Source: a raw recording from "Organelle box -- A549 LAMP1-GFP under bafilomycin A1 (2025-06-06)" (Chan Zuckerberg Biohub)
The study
Live A549 human lung adenocarcinoma cells, endogenously GFP-tagged at LAMP1 (a marker for lysosomes), were given bafilomycin A1 (5 or 50 nM), which blocks lysosomal acidification, or the vehicle DMSO, about 3 h or 20 h before imaging. Nine fields were filmed per condition.

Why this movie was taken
It is one field of the vehicle control, well 04: uninfected cells given DMSO 3 h before the first frame, for comparison with the drug-treated wells. Top left: LAMP1-GFP. Top right: brightfield, one plane. Bottom left: nuclear stain. Bottom right: merge, GFP green and nuclear stain magenta. There are only 4 frames, at 3, 4.65, 5.65 and 6.65 h after treatment, so cells can move, divide or detach unseen between them. Spinning-disk confocal, 0.349 µm per pixel. GFP is a maximum projection that may not span the cells' whole depth. Fluorescence is shown with fixed contrast and gamma 0.7, and the brightest parts can saturate. Nothing was corrected for bleaching, drift or focus. Fields of one well may overlap and are not independent replicates. The recording was not chosen for what it shows.

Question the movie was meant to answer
What do the distribution, size and brightness of LAMP1-GFP structures, and the cells and nuclei, look like over these hours with vehicle alone, and does anything change?

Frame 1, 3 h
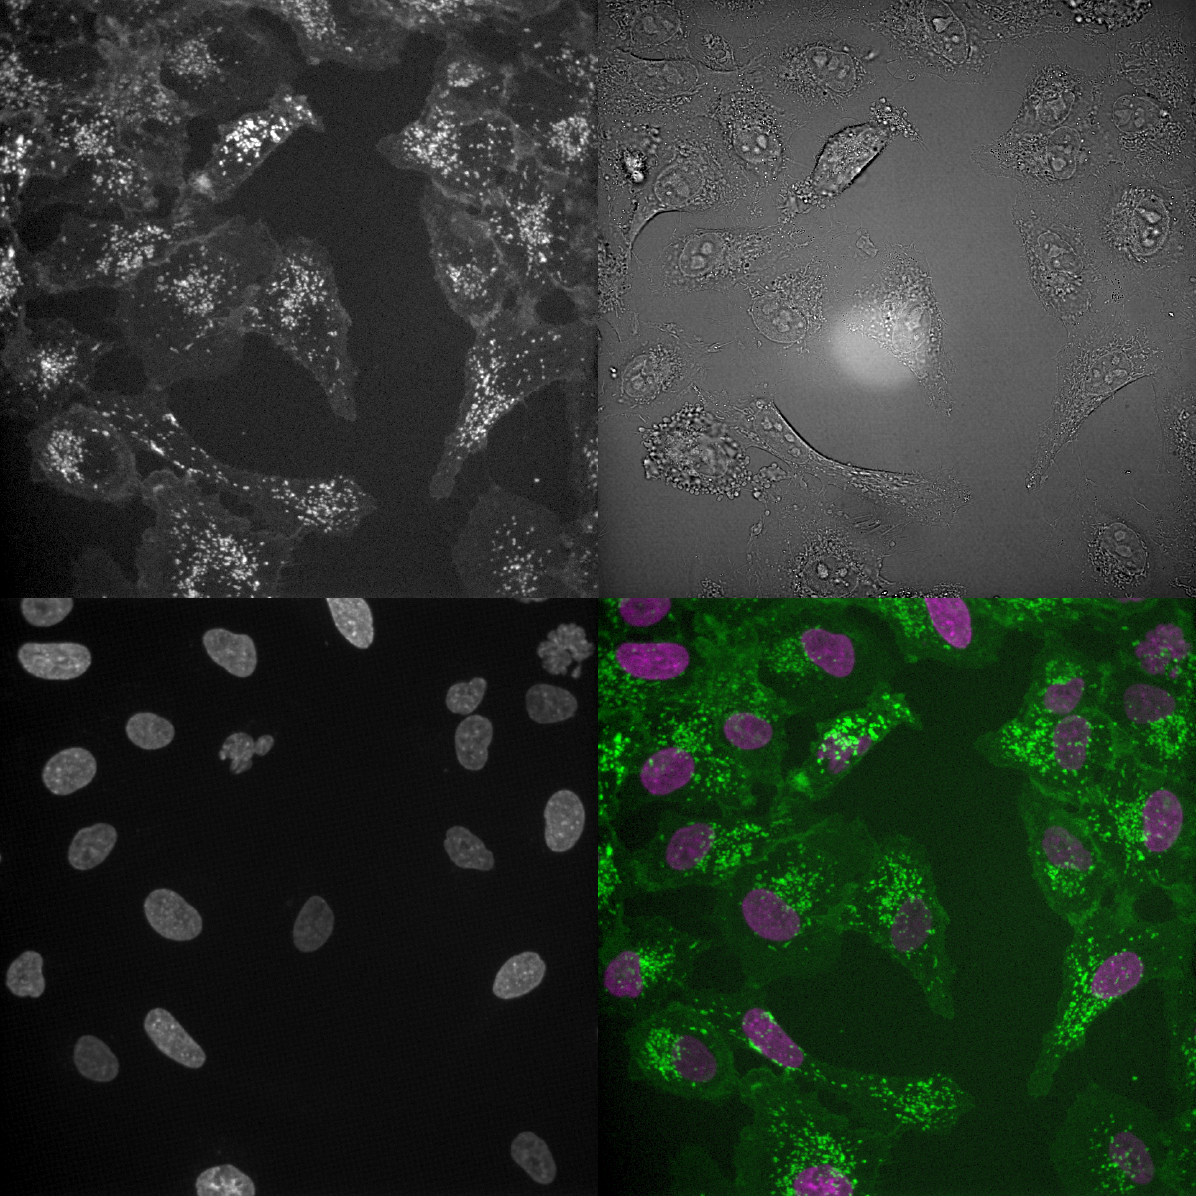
These A549 cells carry GFP on LAMP1, a heavily glycosylated membrane protein of lysosomes and late endosomes. In such cells generally, the V-ATPase pumps protons into these organelles so that their hydrolases can work, while microtubule motors move them between the cell centre and the periphery. Bafilomycin blocks that pump. These cells received only DMSO, so they show the baseline; GFP reports where LAMP1 is and how much is there, not pH.

At 3 h most cells hold many small, separate LAMP1 structures, densest beside the nucleus, probably around the microtubule-organizing centre. In elongated cells bordering the open gap, lysosomes also extend into the long processes, consistent with outward transport. Fainter LAMP1 outlines the cell bodies and some edges, probably from a surface pool plus out-of-focus signal.

Most cells are spread and attached, with smooth oval nuclei and clear nucleoli, and none shows condensed mitotic chromosomes. The baseline is not uniform, though. One narrow cell at the gap has brighter, coarser, crowded LAMP1 structures and a nucleus split into lobes, and a second multilobed nucleus lies near the upper right edge. Faulty division could produce these, as could early death, although their chromatin lacks the intense compaction of late apoptosis. One lower-left cell is ringed by coarse beads around an intact nucleus. Its LAMP1 structures stay in a compact group on one side of the nucleus while beads line the whole margin, so the beads are probably surface blebs rather than swollen lysosomes.

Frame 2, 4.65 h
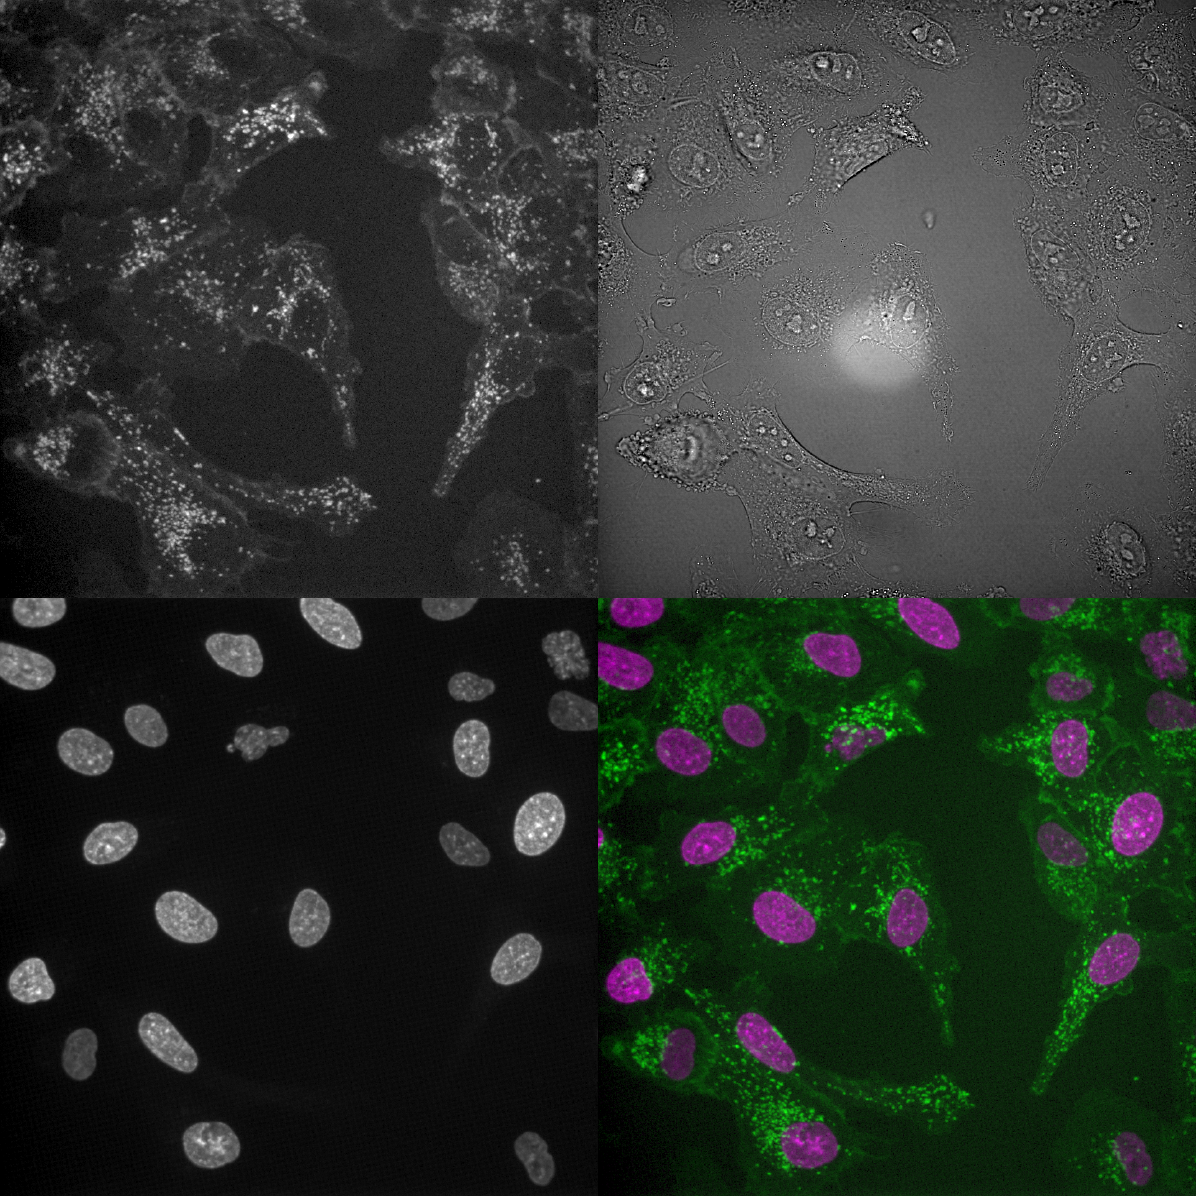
The A549 cells remain attached and motile, and most keep separate LAMP1 structures beside the nucleus and along the processes. The pair of cells in the centre is the clearest exception: each held its lysosomes in a compact group at 3 h, and these groups have now loosened, with puncta spreading around the nuclei and toward the shared border. Net outward transport could do this, as could a change in cell shape. The cell at the bottom edge has moved more than 10 µm further into the field. The right-hand cell of the central pair has a longer, thinner process that still holds lysosomes, probably as it pulls along its adhesions.

The cell with the lobed nucleus has spread from a narrow body into a broader, angular one, and its LAMP1 structures are less crowded. Its nucleus is still lobed, with a small fragment at one end, but has not condensed, which weakens the early-death reading and favours an older nuclear defect. The upper-right multilobed nucleus keeps its lobes but has drawn them closer together. In the lower-right cell a smooth oval nucleus now has a waist. The beaded lower-left cell persists, drawn out to one side.

Nuclear stain rises unevenly: about seven nuclei roughly double or more, while others, including both multilobed ones, barely gain. Neighbours differ this much more readily through cell-specific dye uptake or retention than through focus alone. The brightest LAMP1 structures are about a fifth dimmer; bleaching or focus could explain this, so it is not evidence of LAMP1 loss. No mitotic figure is visible.

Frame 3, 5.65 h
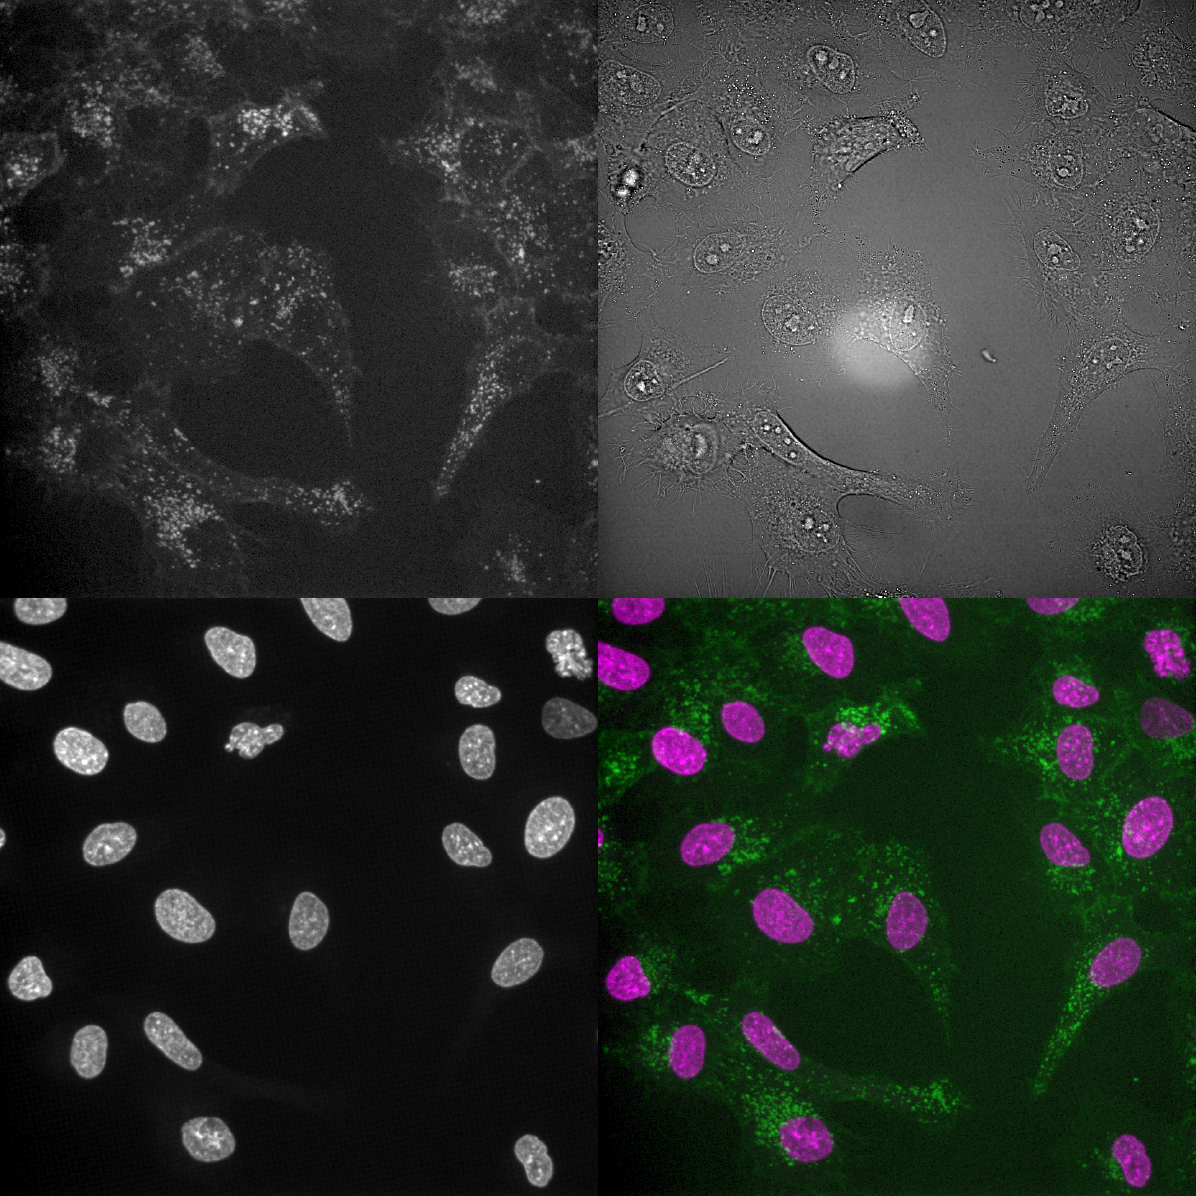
Most A549 cells keep their lysosomal layout through this hour, with LAMP1 structures beside the nucleus and along the long processes bordering the gap, and no general swelling or collapse toward the cell centre. The central pair goes the other way: lysosomes have spread further, so that puncta now bridge the space that separated their two groups.

The clearest shape change is in the lower-left cell. Its marginal beads have largely given way to a flatter body fringed by fine radiating fibres, while its nucleus stays intact and oval. This favours a live cell over a dying one; the fibres could be filopodia during spreading or retraction fibres left by withdrawal. Similar fibres now show around several neighbours, so a lower focal plane may exaggerate the change. In the lower-right cell the nuclear waist persists as a bilobed outline, and its LAMP1 structures lie in a smaller group.

Both multilobed nuclei keep their lobes. Their stain more than doubles, but their outlines shrink by less than a tenth, and ordinary oval nuclei brighten just as much, so the rise does not signal chromatin collapse. This again favours a lasting nuclear defect. The one at the gap still has LAMP1 structures crowded on one side.

About eight nuclei, mostly dim before, make this jump, including those of the lower-left and lower-right cells, while the central nuclei gain little. Cell-specific dye uptake or retention probably explains the pattern, with focus adding to it. LAMP1-GFP is dimmer almost everywhere, by about 30% in the brightest structures, more plausibly from bleaching or focus than from lysosome loss. No cell is visibly dividing.

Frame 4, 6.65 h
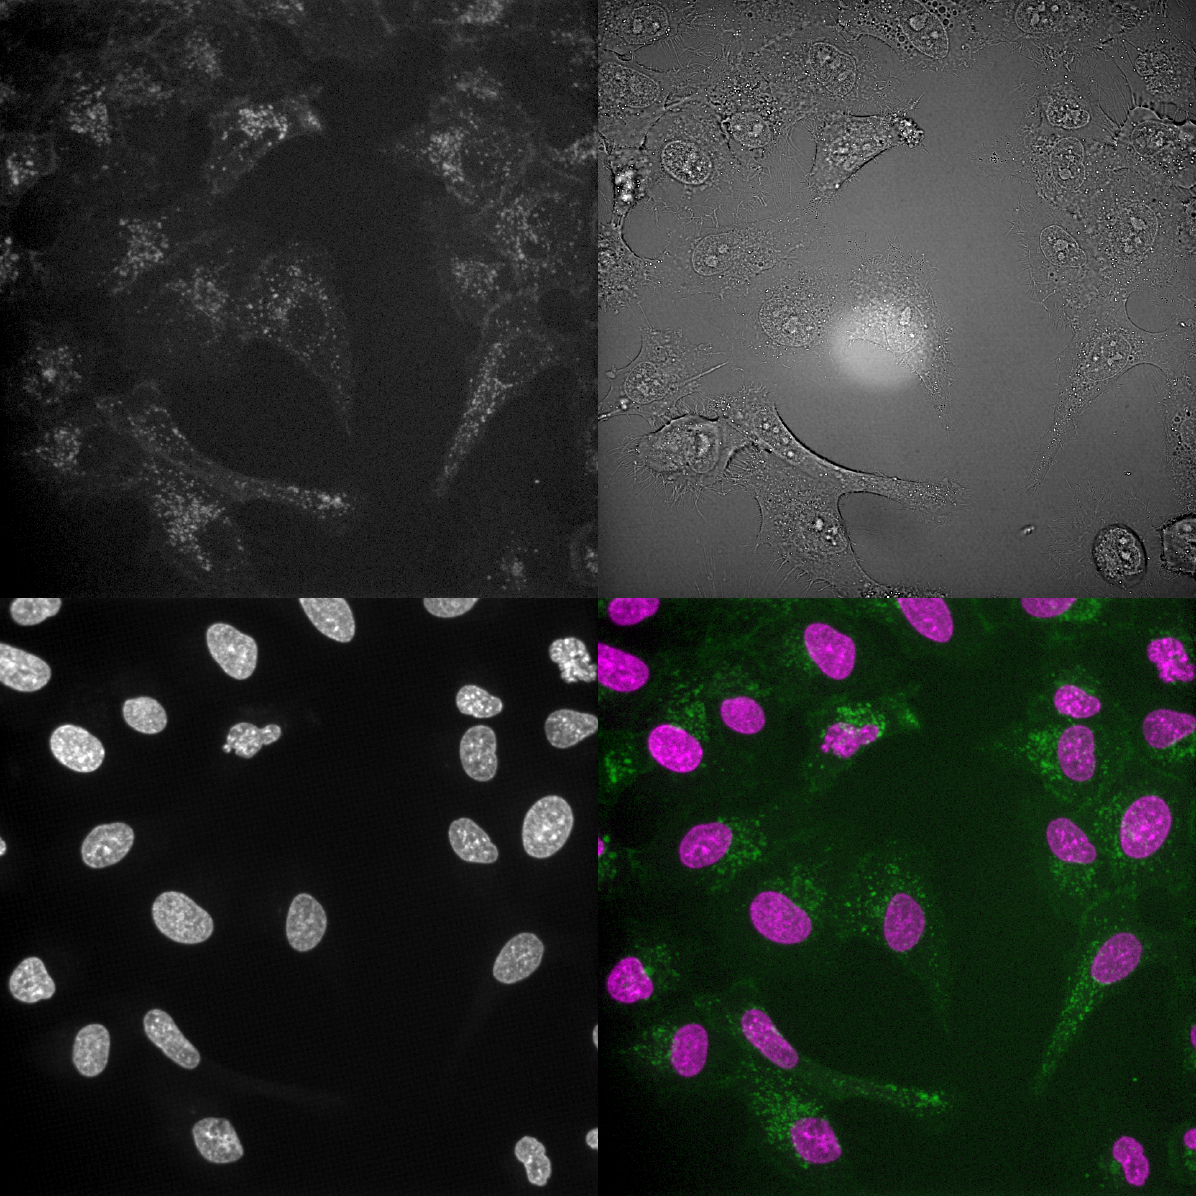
The A549 cells still show separate LAMP1 structures beside most nuclei and along the long processes. In the central pair, puncta that had bridged the space between the cells are again in two groups, one beside each nucleus, much as at 3 h. The spread was therefore temporary, as inward transport or withdrawal of the shared margin would produce. Because the brightest LAMP1 structures dim again by almost 30%, loss of faint peripheral puncta from view could exaggerate this.

Several cells on the right side now look contracted. The lower-right cell has a compact, dark-rimmed body with fine fibres left around it, and its remaining visible LAMP1 structures sit in one tight group. Its bilobed nucleus covers about a quarter less area than at 3 h, without the fragmentation or uniform compaction of apoptosis. The neighbour at the edge, whose LAMP1 was already partly in view, now shows a thick, sharp margin and part of its nucleus. The upper-right cell has a thick edge with taut fibres stretched from it, as when a margin pulls back from its adhesions. Raised contractility or loss of adhesion would fit, and early stress cannot be excluded. Clear, round, dark-rimmed spaces appear in cells at the top and right edges; without matching LAMP1 rings, they could be vacuoles or lipid droplets.

Both multilobed nuclei stay lobed and unfragmented, further favouring a stable defect over apoptosis. The previously dim nucleus of the upper-right cell more than doubles its stain, while most others gain little, consistent with dye entering or staying in different cells at different times. None of the four frames catches a mitosis.

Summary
A549 lysosomes normally receive endocytic and autophagic cargo, acidify through the V-ATPase, and move along microtubules between centre and periphery. LAMP1-GFP reports their position and abundance, not their pH. Under vehicle, most cells kept separate LAMP1 structures beside the nucleus and along the processes bordering the gap, from 3 to 6.65 h, without general swelling or collapse. In the central pair, compact groups at 3 h loosened by 4.65 h, bridged the space between the cells by 5.65 h, and stood apart again by 6.65 h.

The cells themselves were active. By 4.65 h the narrow lobed-nucleus cell had broadened, a central cell had a thinner process, and the bottom cell had moved inward. By 5.65 h the beaded lower-left cell looked flatter, with radiating fibres. By 6.65 h several cells on the right had thick, sharp edges, the lower-right one with a compact body and a smaller, bilobed nucleus, and some edge cells showed clear spaces. LAMP1-GFP dimmed at every step, probably from bleaching or focus, while nuclear stain rose cell by cell, probably through dye uptake or retention. No frame showed mitosis or clear apoptotic chromatin collapse.

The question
The movie answers it partly. The usual distribution, discrete perinuclear LAMP1 structures plus peripheral ones, holds in most cells in all four frames, with no obvious general change in size, although fine size changes cannot be judged. Individual cells can spread and regather their lysosomes within hours, as the central pair did. The brightest structures lost 22 to 30% of their GFP signal per interval. Three other vehicle fields and one 50 nM bafilomycin field also dimmed, so the fall is not drug-specific and should not be read as less LAMP1. Cells stayed attached, but contraction appeared late. Most nuclei kept their outlines; the lower-right one became bilobed and lost about a quarter of its area. The vehicle baseline is itself unsteady: in a field given DMSO 20 h before imaging, many cells had rounded and blebbed, with shrunken nuclei, by the last frame. Late rounding in drug wells therefore cannot be assigned to bafilomycin alone. Separating DMSO from imaging effects needs untreated cells and cells imaged only once at the end.

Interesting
1. Two multilobed nuclei stayed lobed for 3.65 h, although the lobes drew somewhat closer, and one belonged to a cell that spread meanwhile. This suggests viable cells with a past mitotic error or a nuclear envelope defect. Persistence is clear; cause is uncertain. Lamin staining, DNA content and longer tracking from before division would test it.

2. Nuclei gained stain largely in single, staggered jumps of about two- to threefold: about seven by 4.65 h, eight by 5.65 h, including both multilobed ones, and one by 6.65 h. Cells may differ in dye permeability or efflux: in A549 cultures, a changing minority exports Hoechst through ABCG2 (PMC5113006), although the dye here is not named. I am confident of the stagger, less of the cause, because focus may contribute. An ABCG2 inhibitor and focus-controlled stacks would test it.

3. Contraction may be an early sign of imaging stress. The lower-right nucleus narrowed by 4.65 h, before its cell became compact at 6.65 h, when the edge neighbour and the upper-right cell also had sharp or pulled-back margins, and another vehicle field rounded widely by the same time. Blue light can alter cell motility (PMC8718804), but ordinary actomyosin changes, or medium or temperature effects, would fit too. Confidence is moderate for the contraction and low for the cause. Varying the light dose, with actin and caspase reporters, then ROCK inhibition, would help.

